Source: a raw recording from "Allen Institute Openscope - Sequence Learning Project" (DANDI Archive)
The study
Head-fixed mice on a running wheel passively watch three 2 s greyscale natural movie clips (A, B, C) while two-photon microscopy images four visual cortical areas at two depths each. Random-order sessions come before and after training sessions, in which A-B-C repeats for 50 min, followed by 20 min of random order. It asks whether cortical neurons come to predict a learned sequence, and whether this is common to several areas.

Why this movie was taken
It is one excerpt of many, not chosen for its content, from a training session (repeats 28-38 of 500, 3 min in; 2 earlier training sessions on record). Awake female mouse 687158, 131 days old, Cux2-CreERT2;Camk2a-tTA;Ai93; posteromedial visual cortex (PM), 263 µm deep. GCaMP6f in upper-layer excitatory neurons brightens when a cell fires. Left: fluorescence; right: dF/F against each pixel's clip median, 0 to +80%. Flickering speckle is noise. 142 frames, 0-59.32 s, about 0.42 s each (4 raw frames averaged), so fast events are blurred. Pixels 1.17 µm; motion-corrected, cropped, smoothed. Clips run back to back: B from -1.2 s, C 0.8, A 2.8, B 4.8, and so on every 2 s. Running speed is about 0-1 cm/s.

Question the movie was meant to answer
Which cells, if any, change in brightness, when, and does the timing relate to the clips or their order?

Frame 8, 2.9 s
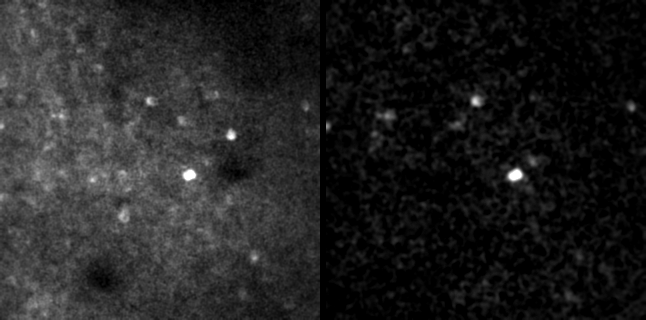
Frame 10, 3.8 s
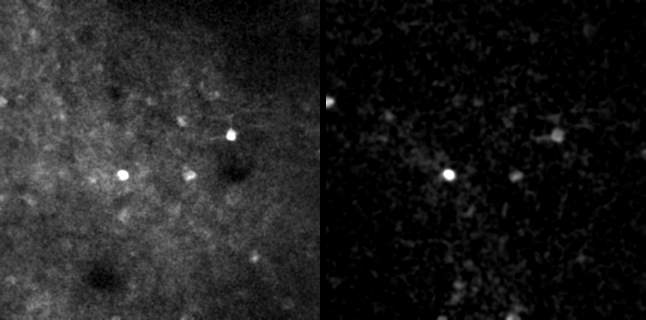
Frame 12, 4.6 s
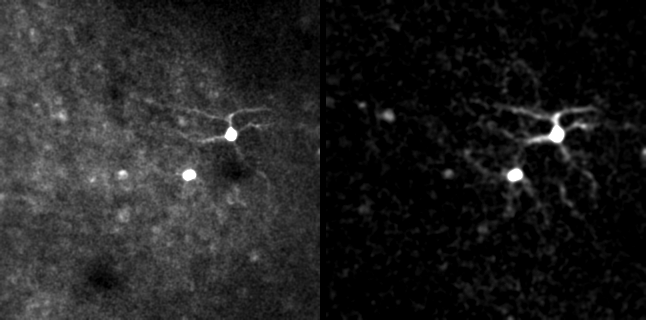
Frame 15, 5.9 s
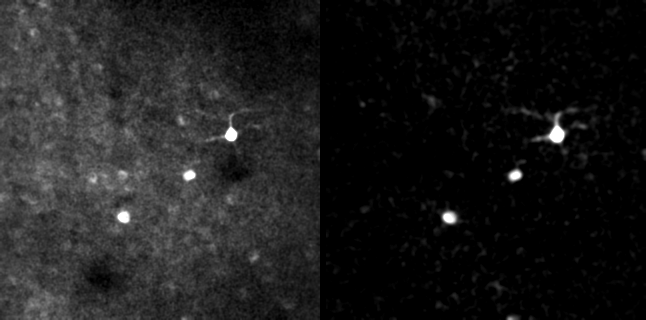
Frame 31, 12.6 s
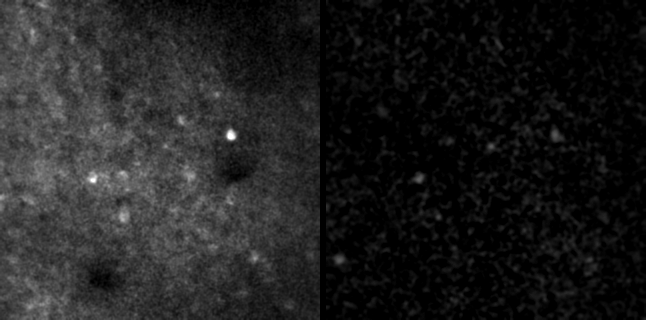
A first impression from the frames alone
One always-bright neuron fills its dendrites once, empties very slowly, then stays flat. Seen: the soma is bright throughout. It saturates the dF/F scale at 4.2-5.5 s with several branches lit. The branches dim, relight together and are gone by about 7 s, while the soma keeps dimming for many seconds (time constant near 3 s in the notes, against under 1 s for typical bursts). It then stays flat to the end. No other cell shows such an extensive lit arbor or so slow a somatic decay. Known: back-propagating bursts or dendritic spikes can load dendrites with calcium, and heavily expressing or nucleus-filled GCaMP cells tend to respond slowly and abnormally. Inference: this may be a calcium-buffered, overexpressing cell, or a rare plateau-like burst followed by a long refractory period. The soma looks uniformly bright, with no darker nucleus, but display saturation could hide one.

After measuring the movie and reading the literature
Bright neuron: fast dendrites, slow cell body
In one very bright neuron a burst lit the dendrites for about two seconds but the cell body for over ten, and the same cell was slow in all four bursts we saw on three days; sensor in the nucleus or slow calcium removal from the cell body could both explain it.

First, what could not be shown. Whether the slow signal lies in the nucleus needs centre and rim of the soma on unclipped pixels. That test was run and is inconclusive, so the cause stays open.

The observation is sound. The brightest resting cell in this posteromedial field (3.06 times background, next 1.80) fired strongly from 3.8 s. Its four main branches lit together, dipped, relit and were gone by about 7 s, with a decay of 0.49 +/- 0.06 s, close to the typical soma (median 0.51 s). Its own soma needed until 16-18 s. At frames 18-22 branches held 2% of their peak and the least-clipped soma edge 22%. So the slowness belongs to the soma, not to the whole cell.

The same cell was slow in 4 of 4 events over three sessions, but its full arbor was clear in only 2 of 4. Two events 21.5 s apart contradict a long refractory period. Bright cells with lit branches also occur in 2 of 3 other mice, one cell each, so arbor lighting is not unique; their decay was not measured reliably.

For nuclear sensor: no dark nucleus at rest, and a profile that narrows after the peak in rec_16015200 (0.34 +/- 0.05 to 0.11 +/- 0.04). Against: that outer bin includes branch roots, the inner ratio hardly changes, and the main movie shows no clear narrowing. Centre-rim lags looked decisive at first, but clipping ordinary control cores makes lags as long as 5 s. Resting brightness does not predict decay across cells. I give nuclear sensor about 45% and slow clearance from a sensor-rich soma about 35%.

Processing: the fixed display range clips the core and does lengthen its apparent plateau. Four-frame averaging hides spikes, smoothing mixes centre and rim, and the 59 s excerpt makes the event look single when the raised start suggests an earlier one. None of these makes branches that recur at the shifted place on another day, or the unclipped dendrite-soma difference.

Nothing in the record mentions this. Nearest opened is PMC9699699, on altered calcium dynamics in nucleus-filled neurons. What remains new is small: one cell in this line with fast branches and a slow soma. Its use is as a caution that such cells may look like persistent responders.

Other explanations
(1) Slow clearance from the whole soma (large volume for its surface, excess sensor binding calcium), no nucleus needed, about 35%. For: fits fast thin dendrites and a nearly constant late profile. Against: profile narrowing in rec_16015200. (2) Continued low-rate firing after the burst, about 13%. For: four-frame averaging hides spikes. Against: branches hold only 2% at frames 18-22, though single spikes may not show in branches. (3) Rare plateau-like event with a long refractory period, about 4%. Refractoriness is contradicted by two events 21.5 s apart in rec_16015216; a dendritic spike cannot be told from back-propagation at 0.42 s per frame. (4) Motion, focus or processing artefact, about 3%. Nearby background stays flat, and the branches recur in another session. Clip-locked response is a separate question: onset is 1 s into one A presentation and not repeated at the others in the main movie.

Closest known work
Nearest opened: PMC9699699 (passages): nucleus-filled GCaMP neurons have altered calcium dynamics, ultralong signals occur in GCaMP6m cultures, and nuclear GCaMP is seen in 6-month transgenic Ai148 mice expressing GCaMP6f. Same: long signals and possible nuclear sensor in a GCaMP6f line. Differs: other reporter, mostly culture and virus, no in vivo dendrite-against-soma timing in the passages read. PMC5904127 (passages): nuclear filling linked to expression level and cell damage in culture. PMC4177405 (passages): filled nuclei as a sign of ill cells, about 5% in AAV-Cre mice of another reporter line, none in Thy1 lines; buffering by sensor offered for slower kinetics. PMC8060029 (passages): recordings, including a Cux2 GCaMP6f line, limited to nucleus-excluded cells. Abstract only: PMC6974354 (soma-dendrite coupling in layer 5), PMC5604087 (epileptiform population events in Ai93 lines; ours is one cell). PMC3777791 and PMC2858873 were unavailable. Left as new: only that this cell in this line shows fast branches with a slow soma.

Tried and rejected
Core-rim lag as proof of a nuclear signal: withdrawn, since artificial clipping of control cores makes similar lags. Comparing rim and core tau: withdrawn, different fit windows. Exponential fits of clipped cores: unstable; other-mouse targets gave the 30 s fit bound (rec_16015310) or 1.0-1.35 s from off-centre peaks (rec_16015418), the latter against a very slow soma. Resting contrast against decay time across all cells: no correlation in any of 6 movies (largest rho 0.39, p 0.08), which speaks against brightness alone as cause. Annulus percentile as arbor detector: contaminated by neighbours. Raw-rate and whole-session traces, and nuclear staining: not available.

